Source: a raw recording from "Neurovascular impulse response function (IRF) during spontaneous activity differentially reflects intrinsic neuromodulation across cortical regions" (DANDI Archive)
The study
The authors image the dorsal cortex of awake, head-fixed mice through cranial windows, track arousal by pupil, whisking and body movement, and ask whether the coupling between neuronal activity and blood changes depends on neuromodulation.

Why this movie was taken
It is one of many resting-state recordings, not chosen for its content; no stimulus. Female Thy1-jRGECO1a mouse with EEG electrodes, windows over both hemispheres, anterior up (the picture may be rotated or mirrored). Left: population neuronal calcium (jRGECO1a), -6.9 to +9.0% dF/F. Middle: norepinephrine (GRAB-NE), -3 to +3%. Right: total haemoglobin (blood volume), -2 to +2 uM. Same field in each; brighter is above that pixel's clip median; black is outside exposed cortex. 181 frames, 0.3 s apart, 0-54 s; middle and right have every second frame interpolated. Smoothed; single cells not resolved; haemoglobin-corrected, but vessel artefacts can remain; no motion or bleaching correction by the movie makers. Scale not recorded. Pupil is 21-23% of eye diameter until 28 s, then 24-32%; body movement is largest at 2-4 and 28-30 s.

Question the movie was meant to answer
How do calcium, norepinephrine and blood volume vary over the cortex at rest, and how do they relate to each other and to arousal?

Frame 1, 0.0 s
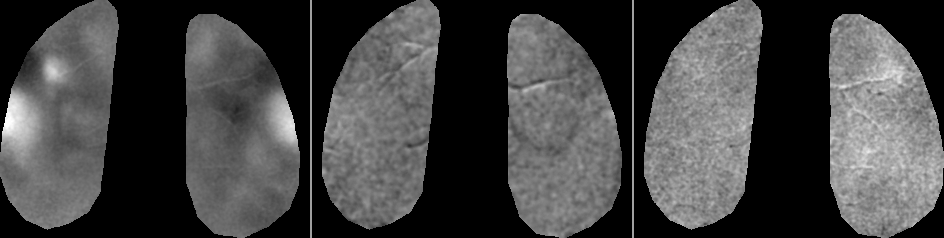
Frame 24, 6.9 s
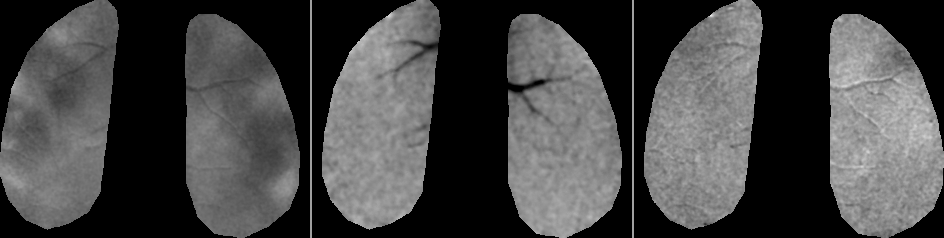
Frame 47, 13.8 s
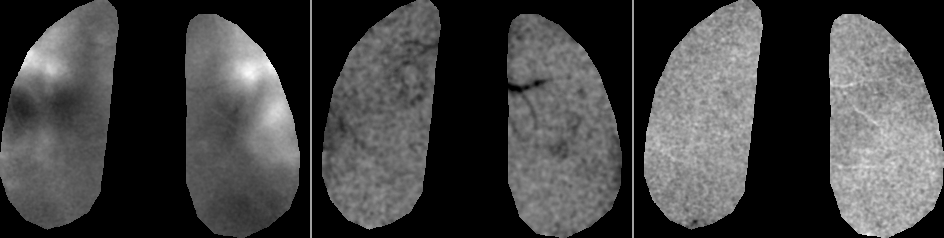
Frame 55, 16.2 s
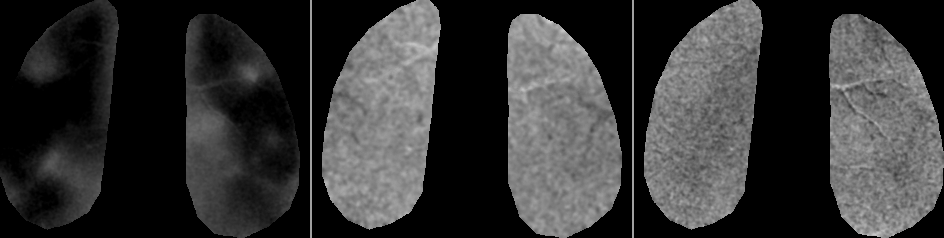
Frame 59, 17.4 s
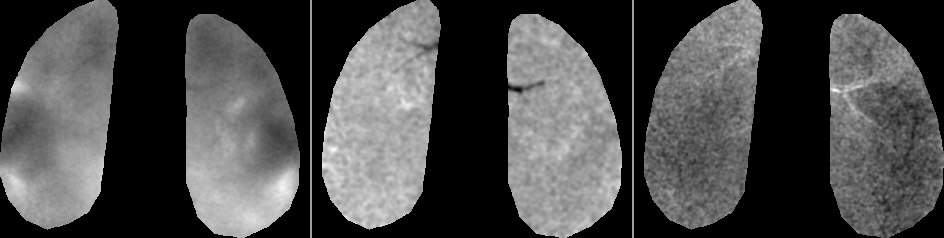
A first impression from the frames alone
One compact anterior patch of cortex switches on and off as a unit at the same place throughout the recording. Seen: a small round focus is active at nearly the same place at 0.0, 1.5, 12.3, 13.8, 25.2, 30.6, 44.7 and 49.2 s. It is sometimes alone (0.0, 44.7 s) and sometimes part of a wider active area. A compact patch at about the same place is selectively quiet at 3.0, 9.0, 10.8, 23.1, 28.8 and 36.9 s while its neighbours are near their median. A similar spot opposite is active with it at 25.2 and 30.6 s, is active without it at 18.3 s, and is a surviving island at 16.2 s. The notes list these as separate foci and do not say that the place recurs. Inference: this could be a cortical module, perhaps a limb or orofacial representation, with local up and down states of its own. A fixed optical flaw is less likely because the sign reverses and the neighbours change independently.

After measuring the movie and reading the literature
A fixed cortical spot repeatedly brightens and dims
In resting mice, a small spot towards the front and side of the cortex repeatedly becomes more or less active than its surroundings at nearly the same place, usually with a partner across the brain, but it is one of several such spots and a true on/off switch was not shown.

First, what could not be tested: raw fluorescence, full-length recordings and cortical area. A vessel or correction artefact is therefore unlikely, not excluded, and the area is unnamed.

The recurrence itself is real. One anterolateral spot has the largest local calcium contrast in the field, at six of eight filter scales. In 17 of its 18 high-contrast episodes a local peak lies within four pixels of the same place, and in 15 of 20 in the mouse's second run. The first reader's 8 active and 6 quiet frames all have the right sign, the quiet ones moderately. Taking both hemispheres, four movies and two mice, 21 of 24 thirds keep a peak within two pixels. Two of the three failures are in the third of run 2 that includes a movement and dilation bout. Mouse 306 shows only a weak candidate.

The spot has a partner across the midline at zero lag (r = 0.61, 0.48), but half or fewer of its high frames are shared. Local blood volume follows with a delay of about 0.6-2 s and fits this place better than haemoglobin elsewhere in four of four comparisons. That is what neurovascular coupling would give (established knowledge); the coupling is not stronger than at most active places, and on the left in run 2 it is marginal.

"Switches on and off as a unit" goes too far. There is no bimodality, though the test would see only states about four standard deviations apart. Most variance is shared with the surround. The spot is one of many: 15 of 24 foci recur in run 2, and random seeds give similar island sizes.

One contrast is worth keeping. In the main run neither focus follows pupil, whisking or body movement, while two other foci in the same frames follow body movement strongly (rho 0.62 and 0.89). In run 2 the left focus again does not, but the right does (0.53). Three of four tests is suggestive only.

I read it as a stable functional domain of sensorimotor cortex, about 80% likely; its cause is untested. Pixel smoothing and median subtraction shape the blobs and the zero level but would not fix their place. Domains that repeat between recordings are published, as are focal homotopic maps in awake mice. Lateral forelimb and tongue-jaw cortex are candidates. The dataset record does not mention it and the paper could not be found. A sound but ordinary finding.

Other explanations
1. Fixed optical or expression hot spot. Against: contrast barely follows the ring (r = 0.13 main left, 0.20 run 2 left) and reverses. For it: slope 1.10, and the right spot in run 2 reaches r = 0.38, so some gain excess is possible. About 5%.
2. Vessel or haemoglobin-correction artefact. Vessels cross the focus, but the aligned contour does not follow one; haemoglobin lags calcium. Needs raw fluorescence, not available. About 8%.
3. Chance recurrence. Against: 17 of 18 and 15 of 20 episodes localise, though episodes were defined at that spot; independent of that, spot maps of the two runs correlate 0.93. About 1%.
4. Two-state module with local up and down states. No evidence for it; the test lacks power for states less than about 4 SD apart, and 0.3 s sampling hides faster ones, so it is unsupported rather than excluded. About 6%.

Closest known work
Nearest: PMC10174627 (passages read). Independent components of widefield calcium give about 115 domains per hemisphere, highly overlapping between recordings of one animal, including lateral motor cortex. Same: fixed compact domains recurring between runs. Left as new: only this focus, its high local contrast, and its haemoglobin follow-up in these clips.
PMC5648115 (passages read): homotopic calcium maps more focal awake than under anaesthesia; delta-band maps stable within windows as short as 30 s. Same: bilateral focal structure. Differs: regional seeds, not local contrast.
PMC5328594 (passages read): consensus and homotopic maps of spontaneous activity. Differs: spike-triggered maps.
PMC10073205 (passages read): lateral forelimb area 0.6 mm anterior, 2.3 mm lateral; stimulation, not rest. PMC6859494 (passages read): tongue-jaw motor cortex 2.1-2.6 mm lateral, 1.5-1.8 mm anterior; task and stimulation. Both are identity candidates only.

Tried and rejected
Could not be run: raw fluorescence before correction, full 10 min recordings, area registration.
Against or neutral: seed-island size and opposite-side correlation are ordinary (68th and 82nd percentile main, 65th and 42nd run 2); bimodality not found but test weak; three of 24 thirds fail in position; run 2 focus only 3rd; mouse 306 weak; run 2 haemoglobin coupling on the left just above its shift level (0.29 versus 0.27) and 65th percentile among places; right focus follows movement in run 2; left contrast variability falls with whisking (rho -0.53, p = 0.004) and body movement (-0.39, p = 0.045) in run 2 only (many tests, not corrected). GRAB at the focus in main is ordinary (52nd percentile).
Excerpting and processing: median subtraction sets the zero, so 'quiet' means below this clip's median; 0.3 s sampling without averaging may alias fast events; smoothing makes blobs but would not fix their place; white clipping flattens peaks. The first vessel overlay was misaligned and replaced.

